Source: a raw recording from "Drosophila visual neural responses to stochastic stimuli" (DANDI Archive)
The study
The authors image neurons of the motion-detection circuit in the optic lobe of living fruit flies viewing visual stimuli. They alter ion channel expression in single cell types to ask how the timing of excitatory and inhibitory inputs relates to the speed tuning of motion detection.

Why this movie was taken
The collection compares Tm3 neurons, excitatory medulla inputs to the direction-selective T4 cells, in control flies and in flies with RNAi against the potassium channel slowpoke in Tm3. This is a female control fly (Tm3_ArcLD), no manipulation listed. Single panel: two-photon fluorescence (930 nm) of the voltage indicator ArcLight in Tm3, which dims slightly on depolarisation. 195 frames, 0 to 59.69 s, about 0.31 s apart; each averages 4 raw frames (8821-9600 of 10060). Times assume 13 Hz; the series header says 3 Hz, taken to be an error. Frames appear already motion-corrected, which can leave black margins and jumps; 1 px smoothing, fixed contrast, gamma 0.8, enlarged 2x. Bleaching is not corrected. Scale, orientation and the stimulus during this clip are not recorded. Voltage signals may be too small to see; horizontal stripes or uniform flicker are probably stray stimulus light.

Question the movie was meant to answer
How does the ArcLight signal of Tm3 neurons behave over time in a control fly during a visual stimulus session?

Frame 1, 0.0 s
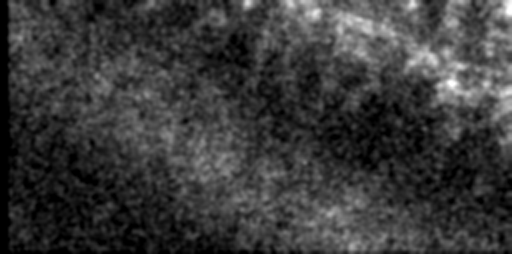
Tm3 neurons carry brightness increments toward motion detection. From other work, each Tm3 has a cell body in the medulla cortex, receives input on its arbors in layers M1 and M5, has its medulla output region in M9/10 (PMC6845231), where it excites T4 dendrites with acetylcholine (PMC5435463), and sends an axon on to the lobula. L1 hyperpolarises when light rises, which lowers its release of inhibitory glutamate and helps Tm3 depolarise; GABA also contributes to this ON response (PMC6845231). T4 compares this drive with differently timed inputs, so the speed of Tm3's voltage swing probably helps set motion tuning. Slowpoke, a calcium-activated potassium channel, helps repolarise other neurons and may do so in Tm3; this control fly should have it intact, providing the baseline for the knockdown.

ArcLight sits in the membrane, so the signal marks where Tm3 membrane is dense. Here a bright, patchy strip of neuropil borders a darker zone, with a fainter, diffuse band beyond it running roughly parallel. These are probably two layers of Tm3 arbors, with sparse thin neurites between them, and the bright clumps may be columnar terminals or bundled branches; individual cells cannot be separated, and the layers cannot be assigned without known orientation. One frame gives resting brightness plus expression level, not voltage. Depolarisation would appear as slight dimming, and averaging over 0.31 s will blunt fast responses.

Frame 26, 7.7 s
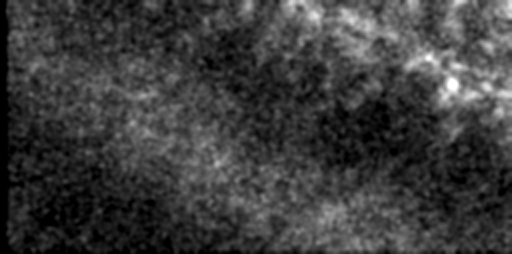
The Tm3 arbors show no voltage response I can separate from movement over these 7.7 s. Both bands of membrane keep roughly their brightness, so there is no sustained, tissue-wide depolarisation or hyperpolarisation large enough to see.

The arbors instead jerk out of place. The denser layer smears for about 1.2 s, from 1.8 to 2.8 s, and again briefly at 5.8 and 6.5 s, with its detail back in between. In the smeared frames the layer's edge survives as a ridge, while compact profiles and the thin processes crossing it are lost. The brain is probably sliding back and forth along the layer, largely within the focal plane and by about the width of the compact bright spot, faster than one averaged frame can resolve; some shift in depth may add to it. Depolarisation should dim ArcLight by only a few percent and leave the arbor's shape intact.

Between jerks the spot sits sharply at the edge of the denser layer, and a thin link joins it to the neighbouring clump at 3.1 and 5.2 s. It may be a small varicosity or a neurite running through the plane. Smaller, faster graded Tm3 responses could still be present, hidden by noise and averaging.

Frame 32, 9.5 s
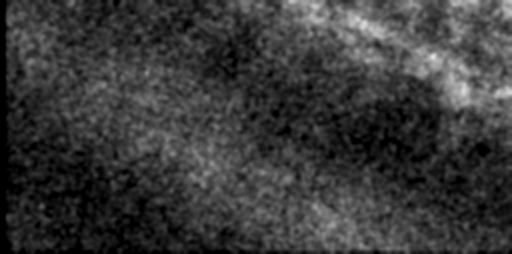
The fly's brain probably moves again, shifting and smearing the Tm3 arbors, so this interval tells us more about arbor structure than about voltage. Fine neurites in the denser layer are best resolved from 8.0 to 8.6 s, when a thin forked process sits beside the bright spot and one limb runs toward it. The link seen earlier is therefore probably real, and the spot may be a varicosity or branch point rather than an isolated profile.

From 8.9 s the processes begin to soften, and by 9.5 s the spot has merged into a broad, dimmer patch. At 9.5 s both layers are also about 6 to 7% dimmer than their average over the clip and the dark tissue about 3%. A shared dip of this size is what a depolarisation might give, but it arrives in the same frame as the smear and reaches tissue with little Tm3 membrane, so I cannot read it as voltage. The loss of detail along the whole layer points to movement during averaging, which erases branches; depolarisation would not.

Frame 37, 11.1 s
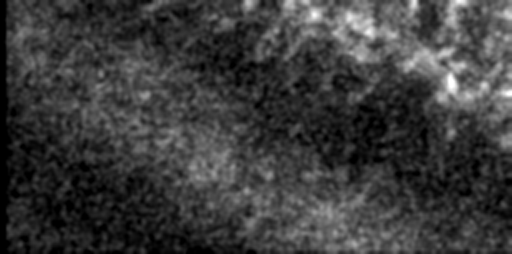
The Tm3 arbors return abruptly to their resting place, probably because the fly's brain settles back after a displacement of about 1 to 1.5 s. The denser layer stays smeared through 10.2 s, when it is again about 6% dimmer and the fainter layer about 3% dimmer than average. By 10.5 s the bright varicosity or branch point has reappeared at the same place along the layer's edge and brightness has recovered, and the spot stays sharp to 11.1 s. Recovery of the same structure within one frame step supports movement rather than a voltage change. Repolarisation could brighten ArcLight slightly, but could not rebuild branches. The cause of the movement, perhaps muscle or gut contraction, is not visible.

The sharp view also shows fine processes leaving the denser layer for the dark zone, including a faint one beyond the bright spot. These may be Tm3 neurites heading toward another layer, as expected of a columnar neuron, though none can be followed across. No change in brightness outlasts the movement, so no shared voltage response is evident.

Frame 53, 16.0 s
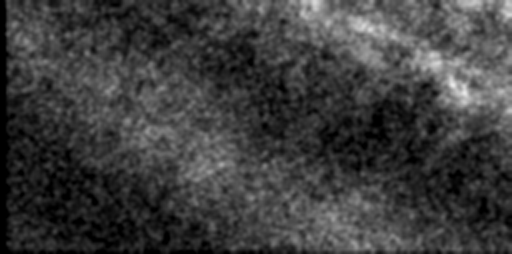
The Tm3 arbors keep their resting place from 11.1 to 15.7 s except for one displacement of about 0.6 s, then are displaced again, with no voltage response that I can separate from this movement. At 12.9 to 13.2 s the bright varicosity or branch point stretches into a streak, the denser layer becomes a ridge, and the processes in the dark zone fade; by 13.5 to 13.8 s the earlier arrangement is back. This reversible change is probably a brief slide along the layer, rather than any remodelling.

By 16.0 s the spot and forked process have merged into a softer ridge along the layer, much as at 9.5 s. Such recurring, reversible loss of detail fits intermittent brain movement, though its cause is not visible. The dimmer spot therefore cannot be read as depolarisation. The fainter layer keeps roughly its brightness, again giving no sign of a large, sustained response shared across Tm3 cells.

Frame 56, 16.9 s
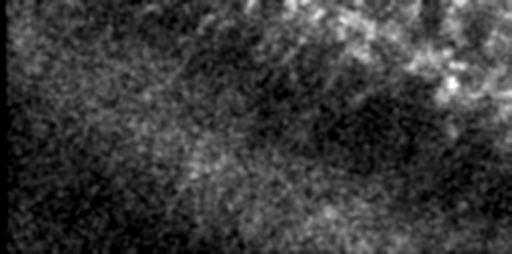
The Tm3 arbors come back to their resting place, this time over about 0.9 s rather than within a single frame step, so the fly's brain is probably settling gradually after the displacement seen at 16.0 s. The varicosity or branch point begins to separate from the soft ridge at 16.3 s, is compact by 16.6 s, and at 16.9 s stands apart from small neighbouring profiles in the denser layer. The whole layer gains detail along with it, so sharper profiles cannot be read as repolarisation.

At 16.9 s several thin, roughly parallel processes cross part of the dark zone obliquely, and a faint swelling lies beyond the bright spot. These are probably Tm3 neurites running between layers; repeated, aligned fibres are what a cell type present in each column should produce, which strengthens the earlier two-layer reading. None can be followed all the way across. In that same frame both layers and the dark tissue are about 5% dimmer than average; because tissue with little Tm3 membrane dims as much, this does not look like a Tm3 voltage response.

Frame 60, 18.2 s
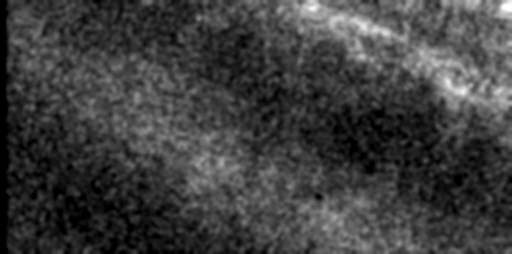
The fly's brain is probably displaced again, smearing the Tm3 arbors that had held their place since 16.9 s. The varicosity or branch point stays compact through 17.5 s, looks smaller and dimmer at 17.8 s, and by 18.2 s is replaced by a short, curved streak within a continuous ridge. Most of the change therefore falls in the last frame step.

The rest of the denser layer changes with it. Until 17.8 s, bright strands separated by dark gaps extend from the ridge away from the dark zone, perhaps Tm3 branches grouped by column. At 18.2 s these merge into a more even haze, while a bright profile deeper in that layer slides in at the edge of the view. The ridge runs along the layer and the lost strands run across it, so the tissue is probably sliding back and forth along the layer within the plane, faster than one averaged frame. Depolarisation could not do this, so the loss of the spot is not a voltage signal. The fainter layer keeps roughly its brightness, so no large shared response is evident.

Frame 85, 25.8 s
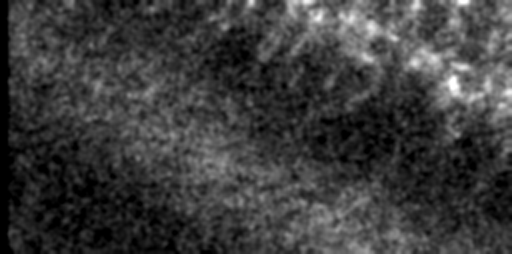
The Tm3 arbors are displaced about four times in these 7.6 s, probably because the brain keeps jerking, and no voltage response can be separated from this. They recover only in part at 18.5 s and soften again at 18.8 s; the varicosity or branch point is back by 19.1 s. The denser layer then smears at 20.0 to 20.3 s, for about 1.2 s from 21.5 to 22.5 s, and more mildly at 24.3 to 24.6 s. The same branches return each time, so the arbor itself is stable.

At 23.4 and 25.8 s a process curves from the bright spot around a dark gap, probably Tm3 branches skirting neurites of other, unlabelled cell types. The faint swelling beyond the spot also recurs, at times joined to it by a thin stalk, which supports a real neurite entering the dark zone. At 25.8 s oblique fibres reappear there. The fainter layer's overall brightness changes little, giving no sign of a large, sustained, shared Tm3 response.

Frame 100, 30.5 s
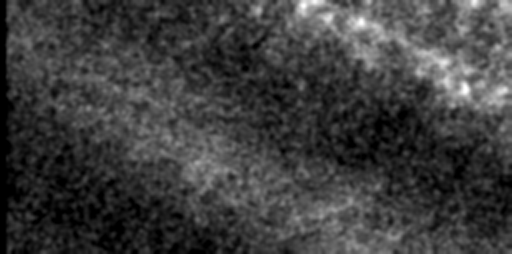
The Tm3 arbors are displaced three times in this interval, mildly at 26.2 s and strongly at 27.7 to 28.0 s and 30.2 to 30.5 s, probably because the fly's brain keeps jerking, and no voltage response stands out from this. The varicosity or branch point is compact from 26.5 to 27.4 s, merges into a ridge with the neighbouring clump at 27.7 to 28.3 s, and is distinct again by 28.6 to 28.9 s, with its curved process and a small separate profile beside it at 29.5 s. By 30.5 s the ridge has returned, and the spot sits farther along it by roughly its own width, so the tissue has slid along the layer.

The oblique fibres in the dark zone and the swelling beyond the spot fade in the strong episodes and reappear between them. A slide along the layer would smear thin neurites that cross it, while the layer's edge, lying along the movement, would survive; this probably explains why a ridge like that at 18.2 s recurs. Depolarisation should dim these membranes without rearranging them. The fainter layer again shows no large, shared response.

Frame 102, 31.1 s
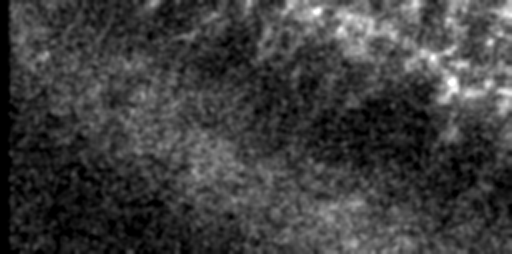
The Tm3 arbors return to their resting place within about 0.6 s, probably as the fly's brain settles back. At 30.8 s the ridge has already broken into broad, soft patches. By 31.1 s it resolves into the compact varicosity or branch point, a short limb on its dark-zone side, and a neighbouring node with a forked process. A thin link appears to join the two, suggesting a beaded, branching neurite along the layer's edge. Repolarisation would brighten this membrane slightly but could not sharpen its branches.

The swelling beyond the spot returns on a faint stalk, and oblique fibres reappear in the dark zone, again consistent with thin Tm3 neurites leaving the layer. A short oblique streak in the fainter layer at 30.5 s is gone by 31.1 s; it may be a neurite that moved with the tissue, or noise. That layer's overall brightness barely changes, so no large shared voltage response is evident.

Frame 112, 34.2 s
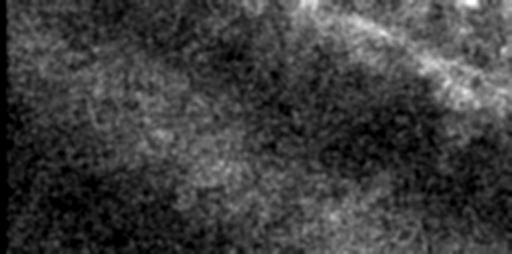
The Tm3 arbors stay in place for over two seconds, one of the steadiest stretches so far, then are displaced between 33.5 and 34.2 s, probably because the fly's brain jerks again. Until then the varicosity or branch point stays bright and compact, and a short profile beside it is clear from 31.7 s. Short parallel fibres leave the neighbouring clump at 32.0 s, and a faint stalk runs beyond the spot at 33.2 s, again consistent with Tm3 neurites entering the dark zone.

By 34.2 s spot, profile and fork are smeared into a continuous, finely streaked ridge, and a bright profile deeper in the layer slides in at the edge of the view, much as at 18.2 s. The ridge again runs along the layer, so the brain probably slides along the same line each time; that alone makes the ridges alike, without the tissue having to stop at one particular position. Depolarisation could not exchange these structures, and the fainter layer's nearly steady brightness shows no large, shared Tm3 response.

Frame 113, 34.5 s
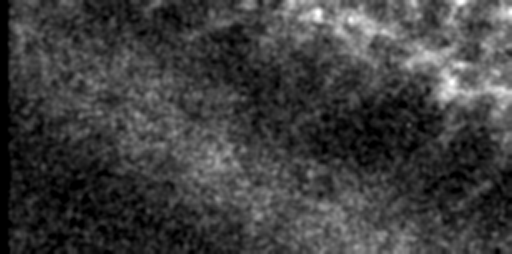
The Tm3 arbors come most of the way back to their resting place within a single 0.31 s step, so the fly's brain was probably away from it for less than about a second. That is quicker than the recovery near 16.9 s and resembles the abrupt recovery at 10.5 s, which suits a brief body movement better than slow drift, though no cause is visible.

The streaked ridge breaks up into the familiar varicosity or branch point, still softer than before, and the neighbouring clump. From the varicosity, a process runs along the dark-zone side of a dark gap in the denser layer, as at 23.4 and 25.8 s. Faint oblique fibres reappear in the dark zone, probably Tm3 neurites leaving the layer. The arbor has therefore not been remodelled, and repolarisation could not restore these branches.

The fainter layer keeps roughly its overall brightness, again showing no large, shared voltage response.

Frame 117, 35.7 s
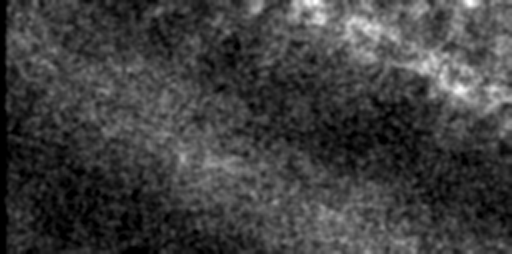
The Tm3 arbors hold their resting place for only about a second, then are displaced within one 0.31 s step, probably because the fly's brain jerks again. The varicosity or branch point is compact from 34.8 to 35.4 s. At 35.4 s a limb from the neighbouring clump runs almost to it, supporting the earlier reading of a beaded, branching neurite. An oblique process in the dark zone at 35.1 and 35.4 s again fits a Tm3 neurite leaving the layer.

By 35.7 s these give way to a ridge with a dimmer spot slightly farther along, as at 30.5 s, probably the same varicosity carried along the layer, and the deeper bright profile at the edge of the view is back, as at 34.2 s. The finer texture of the fainter layer and the dark zone is displaced in the same frame, so the tissue probably moves as one piece. Depolarisation could not rearrange membrane this way, and the fainter layer's nearly steady overall brightness shows no large, shared voltage response.

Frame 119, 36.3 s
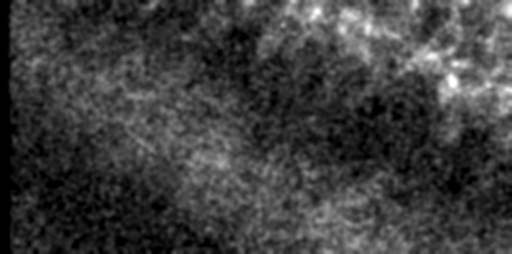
The Tm3 arbors return to their resting place within the last 0.31 s step, so the fly's brain was probably displaced for only about 0.6 to 0.9 s. At 36.0 s the denser layer is still smeared into two roughly parallel ridges, probably two rows of branches drawn out along the layer by the movement; by 36.3 s it has separated into the compact varicosity or branch point, a small profile beside it and the neighbouring node. Slow departure is not seen in either direction here, so a brief body movement remains more likely than drift, though its cause is not visible.

The swelling beyond the varicosity is also clear again, extending into the dark zone as a Tm3 neurite leaving the layer would. Repolarisation could brighten membrane slightly but could not restore these shapes, and the fainter layer's overall brightness shows no large, shared voltage response.

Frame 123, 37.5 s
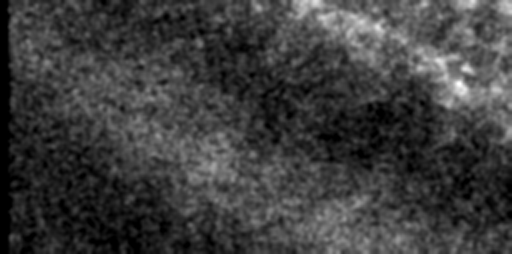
The Tm3 arbors hold their resting place until 36.9 s, then leave it in steps over about 0.6 s, so the fly's brain is probably shifting more gradually than in the last two displacements. Both slow and abrupt movements therefore seem to occur, and a single kind of brief body movement may not explain them all.

While in place, the varicosity or branch point stays compact. Oblique fibres cross the dark zone at 36.6 s, and a short process lies there at 36.9 s, when a thin link also joins the varicosity to the neighbouring node. At 37.2 s the swelling beyond it and most of these fibres have faded. By 37.5 s the varicosity is dimmer and lies farther along the layer by about its own width, still linked to the node, which has moved with it. Node and varicosity shifting together is the clearest sign so far that the brain slides along the layer within the plane, with some smear; depolarisation predicts neither. The fainter layer shows no large, shared voltage response.

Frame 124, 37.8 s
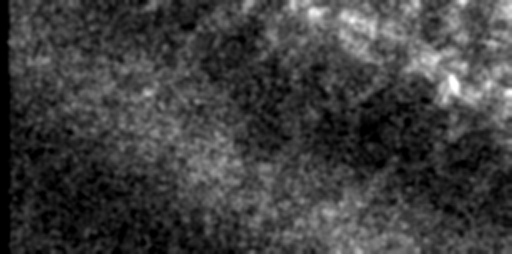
The Tm3 arbors come most of the way back to their resting place within one 0.31 s step, so the fly's brain probably settles back faster than it shifted away. The varicosity or branch point brightens, lengthens and returns nearly to its earlier place. A short limb now lies on its dark-zone side, as at 31.1 s, and another process leads from it along the layer's edge. The bright profile beside it at 37.5 s dims into a broader patch, while the faint swelling beyond it and an oblique fibre in the dark zone reappear.

Neighbouring membranes therefore brighten and dim in the same step. Repolarisation might brighten the varicosity slightly, but would not move or reshape it; a slide back along the layer, with less smear, explains both. The fainter layer's overall brightness shows no large, shared voltage response.

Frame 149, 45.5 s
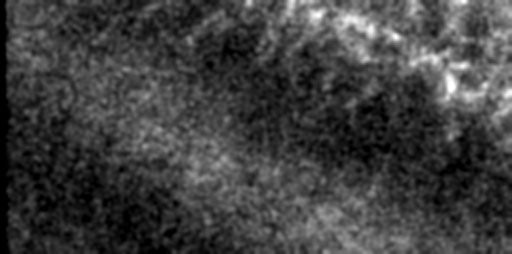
The Tm3 arbors brighten together late in this interval while the fly's brain keeps jerking. From 43.4 s both layers rise, the denser one to about 6% above average at 44.9 s, the largest shared change so far. ArcLight would brighten like this if Tm3 cells hyperpolarised, but the dark tissue brightens by a similar fraction, and nothing shown here links the rise to the stimulus. A change in excitation, or in how much light the tissue passes, is at least as likely, so I cannot call it a voltage response.

The denser layer smears at 38.5 to 38.8, 39.4, 41.5 and 42.5 to 43.1 s, and mildly at 45.2 s. The varicosity or branch point broadens into the ridge in the stronger episodes, and the swelling beyond it and the dark-zone fibres fade, as sliding along the layer predicts.

In the sharper views, several short parallel fibres reach from the denser layer into the dark zone, most clearly at 41.8 s, supporting repeated Tm3 neurites passing between layers. At 44.3 and 45.5 s, processes from the varicosity almost enclose a dark gap. That gap probably holds unlabelled neurites, as suggested earlier, but glia or a trachea could also fill it.

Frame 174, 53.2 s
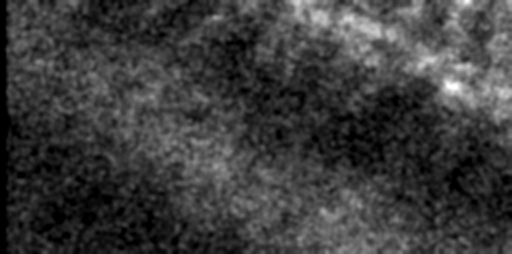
The shared brightening of the Tm3 arbors fades by about 46.8 s, so it lasted about 3 s; averaged from 43.4 to 46.6 s it is roughly 3 to 5% across both layers and the dark tissue, which again argues against a change confined to Tm3 membrane. The brain keeps moving: the denser layer smears at 47.7 to 48.0 s and strongly at 50.2 s, softens mildly at 46.5 s, and softens again at 53.2 s. At 48.0 s the varicosity or branch point is an oblique streak within a ridge, as in earlier displacements. At 53.2 s it stays bright but broadens, while its curved process and the dark-zone fibres fade, as thin neurites crossing the direction of sliding should.

The sharper views between add detail about the arbor. At 50.8 s a thin stalk runs from the varicosity toward the faint swelling, strengthening the reading of a neurite entering the dark zone. At 52.0 s, in one frame only, two roughly parallel strands join the neighbouring node to the varicosity; they may be two neurites, or one doubled by movement during averaging. The fainter layer shows no other large, shared change.

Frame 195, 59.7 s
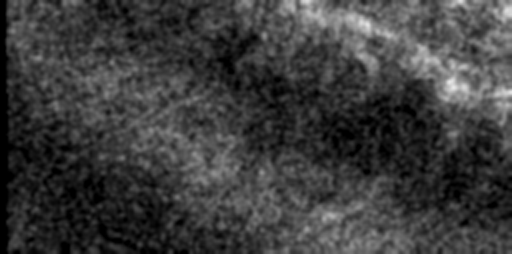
The Tm3 arbors are displaced at 53.5 to 53.8, 55.4 and 57.8 to 58.2 s, and again in part at 59.7 s, so the fly's brain is probably still jerking as the clip ends. Between these displacements the same varicosity or branch point returns, with a limb on its dark-zone side at 56.6 s and a curved thin process beyond it at 54.2 s. Short parallel fibres enter the dark zone at 56.6 s, as Tm3 neurites passing between layers should.

At 59.7 s the varicosity spreads into a broader, dimmer patch, yet the swelling beyond it remains faintly visible, and a long thin streak crosses part of the fainter layer, possibly a neurite. How much is lost probably depends on how far and how fast the tissue slides during the averaged frame.

Over the minute, the arbor keeps its structure. The one sustained brightness change, the roughly 3 s rise near 45 s, also appears in dark tissue, so no voltage response can be claimed. Small stimulus-locked Tm3 signals remain untested; finding them would need averaging over known stimulus times, with displaced frames excluded.

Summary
From other work, L1 hyperpolarises when light rises, which relieves Tm3 of glutamate inhibition, with GABA also contributing (PMC6845231). Tm3 depolarises and excites T4 in M10 (PMC5435463), and slowpoke may help it repolarise. Over this minute the Tm3 arbors kept their structure: a dense, patchy layer, a dark zone crossed by thin neurites, and a fainter, diffuse layer, probably two arbor layers of the same cell type. What changed most often was their position. The tissue jerked out of place about 25 times, at irregular intervals of roughly two seconds, usually for one or two frames and at most for about 1.2 s (1.8 to 2.8 and 21.5 to 22.5 s). Compact profiles and thin crossing fibres then smeared into a ridge along the layer, as at 10.2, 18.2, 30.5, 34.2, 37.5, 41.5, 50.2 and 55.4 s, and the same branches returned, sometimes within one 0.31 s step (10.5, 34.5 s). The brain probably slides along the layer, largely within the focal plane and by about the width of the bright varicosity or branch point; sharp views shifted along the layer reproduce most of these frames. Some movement in depth is not excluded.

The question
The movie answers this only partly. Tm3 ArcLight brightness in this control fly is broadly stable: the denser layer ends where it began, the fainter layer gains about 3%, and no bleaching is evident. The clearest sustained change is a rise of roughly 3 to 5% from 43.4 to about 46.8 s, shared by both layers. Hyperpolarised Tm3 cells would brighten, but dark tissue with little Tm3 membrane brightens by a similar fraction, so a change in excitation or light collection is at least as likely. Single-frame dips of about 5 to 7% also occur; those at 9.5 and 10.2 s coincide with movement, and the one at 16.9 s is shared by dark tissue. The movie does not show how Tm3 responds to the stimulus: its timing is unknown, expected changes are a few percent, about the size of these fluctuations, and averaging over 0.31 s blunts fast signals. It cannot show an effect of slowpoke without knockdown flies.

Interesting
First, the Tm3 arbors repeatedly slide along one line. I am fairly sure the tissue moves, but unsure why. Gut or proboscis movement, or the muscles that move the fly's retina (PMC10103069), could each do it. In a similar minute another control fly was displaced only about four times, so this is not a fixed feature of the preparation. Filming the body during imaging with a voltage-insensitive second fluorophore would test the cause, and show whether the rise near 45 s is voltage or optics.

Second, the persistent bright varicosity seems linked to a neighbouring node (3.1, 5.2, 35.4, 36.9 s). It could be a presynaptic swelling, a branch point or overlapping cells; confidence is low. Sparse single-cell labelling with a presynaptic marker would tell.

Third, roughly parallel neurites enter the dark zone (16.9, 41.8, 56.6 s), while others skirt a dark gap (23.4, 45.5 s). The fibres probably connect layers column by column, with moderate confidence; the gap could hold unlabelled neurites, glia or a trachea. A high-resolution stack with neuropil, glial and tracheal labels, matched to the connectome, would test both.

